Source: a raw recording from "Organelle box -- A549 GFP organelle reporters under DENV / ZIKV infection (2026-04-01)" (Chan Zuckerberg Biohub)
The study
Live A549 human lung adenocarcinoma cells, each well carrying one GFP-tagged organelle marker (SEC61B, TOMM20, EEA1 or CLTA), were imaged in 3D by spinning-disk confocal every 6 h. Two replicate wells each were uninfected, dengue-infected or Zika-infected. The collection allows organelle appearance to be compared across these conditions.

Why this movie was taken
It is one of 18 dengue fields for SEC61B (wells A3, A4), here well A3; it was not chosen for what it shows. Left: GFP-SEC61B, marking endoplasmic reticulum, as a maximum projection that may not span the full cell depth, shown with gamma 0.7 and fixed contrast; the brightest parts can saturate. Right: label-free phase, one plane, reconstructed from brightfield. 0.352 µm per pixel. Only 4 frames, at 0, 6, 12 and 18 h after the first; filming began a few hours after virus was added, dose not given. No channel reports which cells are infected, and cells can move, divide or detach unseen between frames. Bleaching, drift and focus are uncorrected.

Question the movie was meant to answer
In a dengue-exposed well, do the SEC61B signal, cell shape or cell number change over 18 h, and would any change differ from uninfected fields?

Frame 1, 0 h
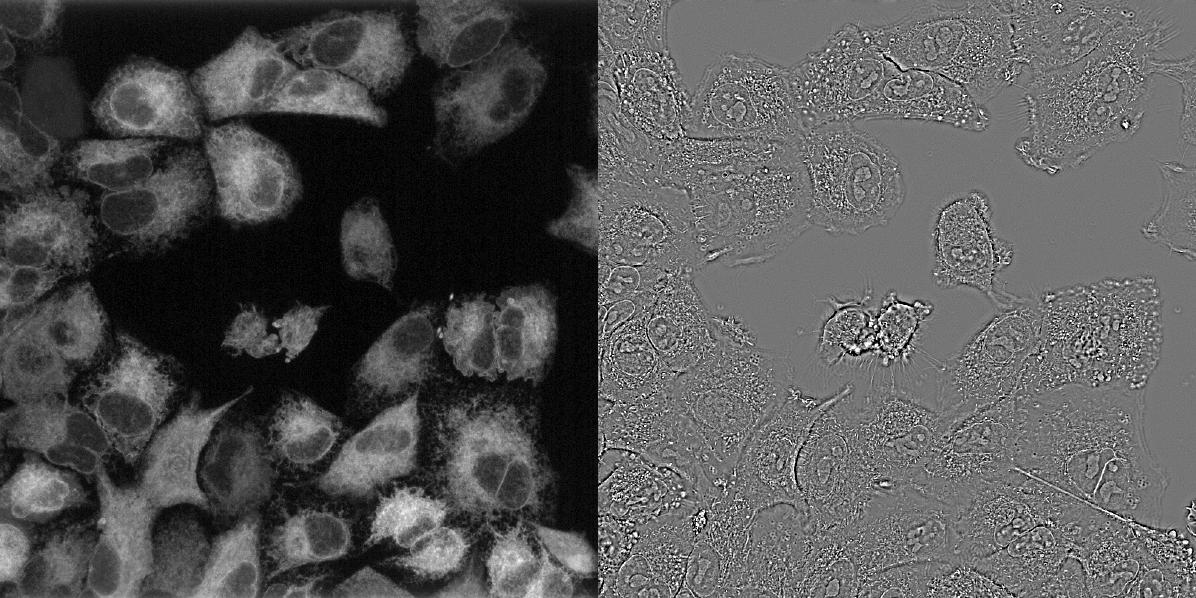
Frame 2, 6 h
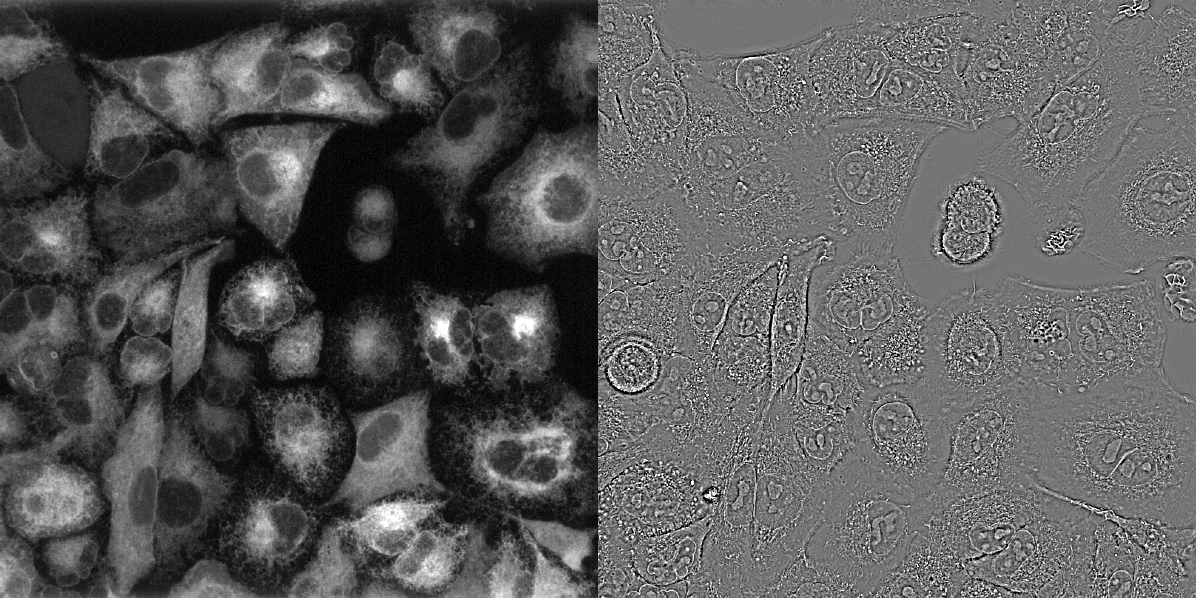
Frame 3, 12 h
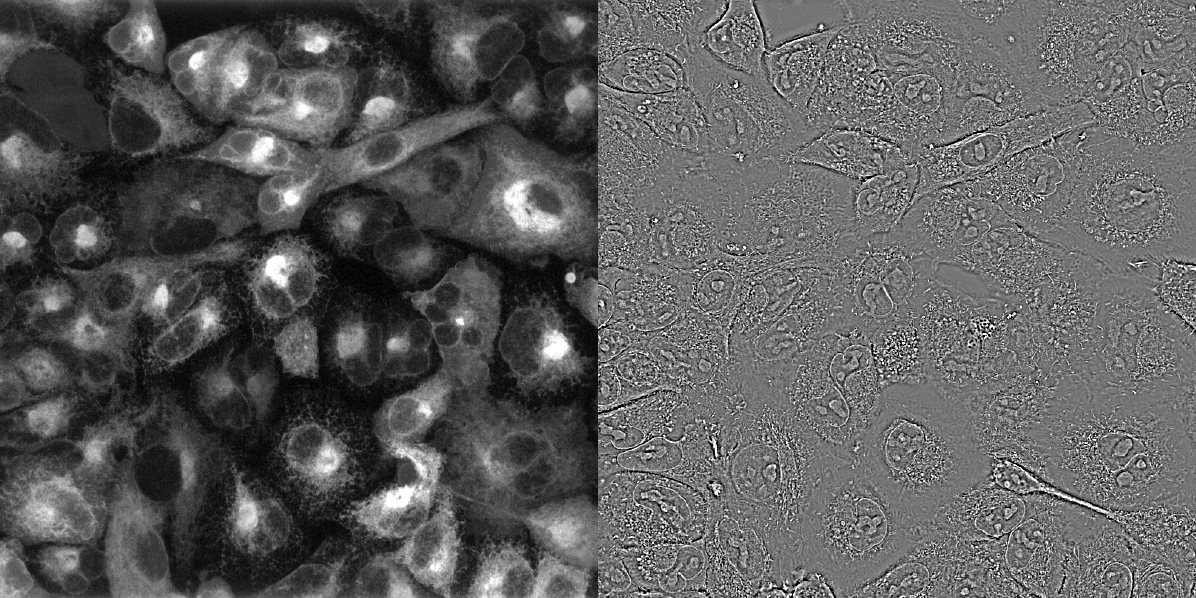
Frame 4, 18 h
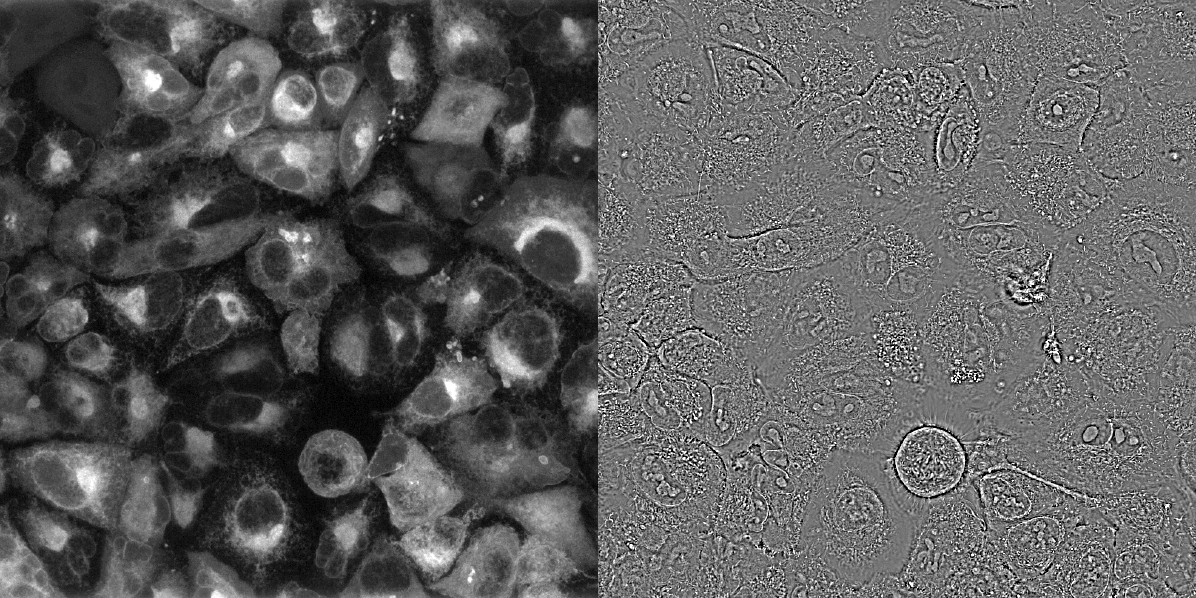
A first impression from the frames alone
An apparently anucleate cell body persists about 12 h with no ER mass, while its likely sister forms one. Seen: a small cell with textured ER and no visible nuclear shadow keeps nearly the same place and form at 6, 12 and 18 h. Its neighbour has paired nuclear profiles, a strong mass at 6 and 12 h, and several foci at 18 h. Inference: an unequal division could have left both nuclei in one cell and made a natural cytoplast. If so, this is an accidental test of whether ER gathering needs a nucleus, a centrosome or ongoing gene expression. Dengue RNA replicates in cytoplasm, so lack of a mass could also mean the fragment received no virus or no centrosome. ER overlying a small nucleus could hide it.

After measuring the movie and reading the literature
Small cell without visible nucleus lacks ER clump
In a dengue-exposed culture, one small granular cell shows no visible nucleus at three time points over 12 hours and never forms the bright ER clump most neighbours form, but these images cannot tell whether it truly lacks a nucleus, was infected, or is sister to the two-nucleus cell beside it.

The decisive tests are missing: no DNA or z-stack for a nucleus, no infection marker, no filmed division. What follows concerns one cell in one of six movies.

Most cells in this dengue-exposed field gather ER into a bright mass beside the nucleus between 6 and 18 h. A blob count rises 13, 31, 48, 51 here, 7 to 45 and 18 to 48 in two other dengue fields, and 7 to 23 in a Zika field. The two uninfected fields end at 9 and 12, although one reaches 21 at 12 h. This resembles published perinuclear ER concentration by flaviviruses (PMC10754076).

One small cell below the binucleate cell shows no nuclear outline at 6, 12 and 18 h. Its ER mass index is 1.67, 1.28 and 1.41, against 3.47 and 4.20 in that neighbour at 6 and 12 h. In matched windows only 1 of 47 other listed cells has a lower ratio at 12 h, but 8 of 46 do at 18 h. Its integrated GFP falls about 40% while mean GFP in cell-covered area stays near 0.21. This is seen.

Absence of a nucleus is inferred. The nuclear-shadow index is below 11 of 11 small nucleated controls at 6 and 18 h and below 10 of 11 at 12 h, at three disc sizes. But both members of the contracted 0 h pair score 0.12 and 0.105, and 8 of 47 and 8 of 46 cells in a wider, less carefully centred list score lower still. Compact cells in other movies hide their nuclei too. The maximum projection can itself produce the appearance, by laying ER above a nucleus over its shadow, and the single phase plane can miss a nucleus. I put true anucleation near 45%.

Lineage is weaker. The 0 h pair is almost equal in area and signal, neither partner is visibly binucleate, and other small nucleated cells nearby at 6 h could be its daughters.

Cause is untested. Other cells also have no bright mass: by absolute brightness 10-12 of 47 are dimmer at 12 h and 3-8 of 46 at 18 h. At 6 h this cell had a mild central ER peak like two small nucleated cells. It may simply be uninfected. Published ZIKV work finds viroplasms form without centrosomes (PMC8699624), so a missing centrosome alone is an unlikely reason.

No paper accompanies the data, and searches found no natural cytoplast in a flavivirus culture. The archive's z-stack and virtual nucleus channel would be the first check. This is a single suggestive cell, not a test of whether ER gathering needs a nucleus.

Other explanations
1. Nucleus hidden by overlying ER or out of the phase plane, about 45%. For: compact cells and the 0 h pair hide theirs. Against: three frames over 12 h, and the spread shape at 6 h.
2. Dying or shrunken cell with condensed contents, about 10%. For: area and GFP fall, coarse phase granules. Against: attached and intact for 12 h.
Separate questions, not exclusive of these:
3. Sister of the binucleate cell by unequal division, about 20%. For: the two occupy the site of the 0 h pair at 6 h. Against: the pair is nearly equal in area (238, 213 um2) and integrated GFP (368, 399), neither member is visibly binucleate, and two small nucleated cells at x about 150, y 310-362 at 6 h could be the daughters instead. The binucleate cell could also have moved in. Untestable at 6 h gaps.
4. No mass because uninfected or infected late, about 40% as the reason. No marker to test it.

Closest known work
Nearest opened: PMC10754076 (passages). Same: flavivirus gathers ER into large perinuclear compartments by cluster growth, merging and convergence, independent of microtubules and actin. Differs: mainly ZIKV; no enucleated cells in the passages read. Left as new: only the suggestion, from one cell, that a body without a visible nucleus fails to gather ER.
PMC8699624 (opened, passages): ZIKV viroplasm formation not significantly impaired without centrosomes, so a missing centrosome alone is an unlikely cause. Differs: ZIKV, SNB19 cells, nucleus present.
PMC5294983 (opened by term search): review of the nucleus in flavivirus replication; no match for enucleat/cytochalasin; abstract says replication can occur wholly in cytoplasm.
PMC4910772 (opened, passages): binucleate cells from failed cytokinesis; no anucleate sister in the passages read.
PMC7500557, PMC12341899 (abstracts only): artificially enucleated cells studied for mechanics and migration; no virus.
Older work on group B arboviruses in enucleated cells is recalled from memory and was not found by search: an untested lead that could lower novelty.

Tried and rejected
Drift, saturation and field bleaching as causes: rejected. Phase registration failed (jumps up to 266 px) and was not used. In my first draft the rising whole-field median was used as a bleaching control; that was wrong, because cell cover rose from 59% to 80%, and it is replaced by the mean in cell-covered area. Proof of anucleation by shadow or phase smoothness: rejected, since the 0 h pair and compact cells also score low. Lineage by signal: rejected; integrated GFP is 767 for the pair and 1930 for binucleate plus fragment, but maximum projection does not conserve signal as cells spread. Uniqueness of the missing mass: rejected.

